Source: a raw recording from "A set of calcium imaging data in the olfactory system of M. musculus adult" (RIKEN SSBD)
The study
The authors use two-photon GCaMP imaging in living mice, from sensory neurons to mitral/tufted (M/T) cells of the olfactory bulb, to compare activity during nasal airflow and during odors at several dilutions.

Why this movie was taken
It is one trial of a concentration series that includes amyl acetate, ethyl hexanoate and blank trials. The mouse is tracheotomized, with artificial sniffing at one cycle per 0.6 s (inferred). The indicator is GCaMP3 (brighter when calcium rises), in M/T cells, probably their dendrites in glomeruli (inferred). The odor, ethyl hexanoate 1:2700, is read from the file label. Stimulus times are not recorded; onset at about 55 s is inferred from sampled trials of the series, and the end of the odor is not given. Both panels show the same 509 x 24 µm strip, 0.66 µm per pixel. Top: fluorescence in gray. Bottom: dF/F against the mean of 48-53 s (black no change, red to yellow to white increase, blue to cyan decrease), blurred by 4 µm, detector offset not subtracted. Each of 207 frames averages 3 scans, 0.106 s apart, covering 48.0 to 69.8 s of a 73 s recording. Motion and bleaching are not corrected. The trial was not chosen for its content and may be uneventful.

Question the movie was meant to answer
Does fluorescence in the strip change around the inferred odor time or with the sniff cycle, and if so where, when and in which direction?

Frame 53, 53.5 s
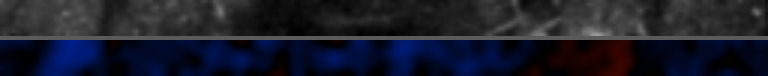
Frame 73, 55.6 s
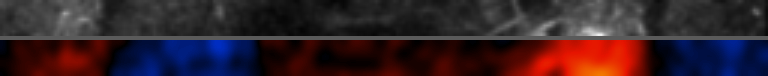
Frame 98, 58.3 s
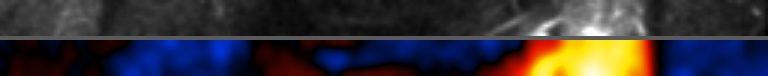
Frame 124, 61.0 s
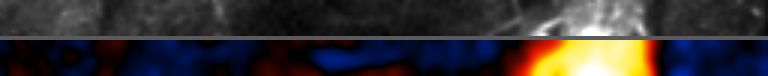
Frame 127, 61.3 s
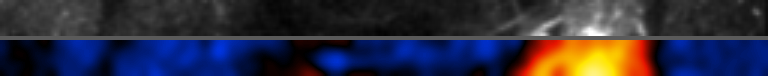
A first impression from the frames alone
Two unexcited regions lose their airflow peak on the very sniff that excites the main glomerulus. Frames: at 55.6 s both regions are low when their next airflow peak is due, while the main glomerulus jumps. Over the following sniffs their rhythm falls to about a third and a fifth. Established knowledge: suppressed M/T calcium often accompanies reduced glutamate input, and short-axon and periglomerular cells can inhibit between glomeruli. Inference: the same-sniff onset leaves little time for slow adaptation, so it suggests fast lateral inhibition or an odor that directly lowers airflow-driven sensory release.

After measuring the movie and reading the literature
Odor cancels some glomeruli's airflow rhythm within one sniff
In one odor trial, two areas of the mouse smell center that pulsed with every artificial sniff missed their next pulse just as a brighter area switched on, but other trials show that the dimming at the right end does not need that bright area, and its cause was not tested.

What could not be tested comes first: cause. There is one trial per condition from one mouse, no imaging of sensory input, no silencing of interneurons and no stimulus trace. The blank also counts partly against the finding. Its right end (R) dips, to 78% then 73% of its rhythm, while two other regions respond strongly, so valve switching or residual odor may contribute.

What is seen is clear. Before ethyl hexanoate, the region beyond the left gap (L) and R brighten about 1.67 times per second with airflow. Both reach a normal trough at 55.42 s and then 2 of 2 fail to rise. At 55.63-55.74 s they are 7 to 11 standard deviations below expectation, as the main glomerulus (M) jumps. All 12 preceding peaks are positive and the following 4 negative. Across five movies, 0 of 55 pre-odor sniffs per region fall as low. The loss covers 25 of 27 blocks in L and 19 of 21 in R. Rhythm falls to 24% and 17%, then largely recovers. Motion, clipping and offset do not explain it. Averaging three scans hides the order within the sniff but cannot erase the cycle.

The other trials narrow the interpretation. R is suppressed in 4 of 4 odor trials, and in 3 of these M is suppressed too, not excited. M is therefore not needed for R; for L it cannot be excluded. L dips first in 3 of 3 amyl acetate trials, only briefly at 1:900, and is later excited. At 1:100 another region rises one sniff before L and R fail, so same-sniff coupling is not a rule. The middle of the strip also loses part of its rhythm (to 70%, then 64%, here), so some loss may be general.

The speed argues against slow adaptation, as the reader inferred. It does not choose between inhibition in the bulb and weaker sensory drive.

The nearest paper I opened, PMC8059884, finds that suppressed M/T glomeruli nearly always have reduced glutamate. PMC6597857 cites suppression of ongoing activity in about a third of M/T cells, and PMC11908152 reports excited and suppressed glomeruli side by side. What remains is the single-sniff loss of an airflow peak and, for R, its independence from M. The probable source, Iwata and colleagues 2017, could not be read; only the file name suggests that it plots this trial.

I rate this a well-measured example of a known kind. Direct odor inhibition of airflow-sensing neurons is possible (about 15%). Imaging sensory terminals or glutamate in R, unaveraged, repeated and with a clean blank, would decide.

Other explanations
1. Reduced sensory input (receptor-level or presynaptic): about 40%. For: PMC8059884, suppressed M/T calcium nearly always has suppressed glutamate. Against/untested: input not imaged.
2. Postsynaptic inhibition by glomeruli other than M: about 35%. For: early excitation elsewhere (at 1:100 it leads the suppression by about one sniff). Against: PMC8059884 finds little evidence for suppression without reduced glutamate. Untested.
3. Inhibition driven specifically by M: about 5% for R, 15% for L. Against: R suppressed in 3 of 3 Aa trials without M excitation.
4. Valve or flow disturbance as full cause: about 10%. For: in the blank R dips and A and mid rise strongly; in the odor trials the mid rhythm also falls (to 70% then 64% here, 39-54% at first in Aa), so part of the loss may be general. Against: L keeps 98% in the blank; A first rises to 137% here.
5. Slow adaptation or bleaching: below 2%.
6. Motion, clipping, light spill from M: below 2% (spill would brighten, not darken; a check shows the loss is strongest away from M).
Shares are judgment, not computed, and routes 1 and 2 may act together.

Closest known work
Nearest opened: PMC8059884 (passages). Same: odor suppression of M/T calcium in single glomeruli, in 21% of glomerulus-odor pairs in awake mice, nearly always with reduced glutamate. Left as new: only that an airflow-locked peak is lost within one sniff, with a normal trough before it, in a tracheotomized mouse, and that R's loss occurs with or without M excitation. Not seen in the passages read; not all of the paper was read.
PMC6597857 (passages): artificial inhalation and M/T imaging; cites suppression of ongoing activity in about a third of M/T cells, more at 2 Hz inhalation (Economo 2016, not opened). Differs: single inhalations at 0.25 Hz.
PMC11908152 (passages): M/T glomeruli excited and suppressed in one field, suppression grows with excitation. Differs: awake; no sniff-resolved onset in passages read.
PMC7335155 (passages): antagonism in sensory neurons, for mixtures, not airflow.
PMC3610170 (passages): sniff-locked M/T signals in clean air.
Inagaki 2020 and Iwata 2017: known by citation only, not opened.

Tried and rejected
Against the reading: (a) R dips in the blank (78%, then 73%), and the blank is not neutral because A and mid respond strongly; (b) in the mid region the rhythm also falls without a lasting level drop at onset, so the loss is not confined to L and R; I withdraw the earlier statement that mid simply keeps its rhythm; (c) at 1:100 suppression comes one sniff after A begins to rise; (d) L's early dip at 1:900 lasts about one sniff; (e) Aa900 shows motion of up to 3 display pixels at 52.8-53.8 s, before onset, so its baseline is less reliable.
Could processing have made it? The mean of 3 scans per frame (0.106 s) cannot remove a 0.6 s cycle, but hides the order of M and L/R. The blue color depends on the 48-53 s baseline and downward drift; the gray-panel rhythm and the sniff-by-sniff comparison do not. The offset changes absolute dF/F, not the ratio. The 24 micron strip hides possible drivers. The excerpt includes before and after.
Rejected: phase shift (about 0.06 cycle for L), duplicated frames, clipping, whole-pixel motion in this trial, M needed for R. Not testable here: input versus output, silencing interneurons, trial-to-trial reliability, unaveraged latency, odor arrival at the nose, focus change (pattern correlation of the left region falls to 0.87 here during odor, which uneven calcium changes alone could cause). A check returned nothing; rerun as 27 and 28.

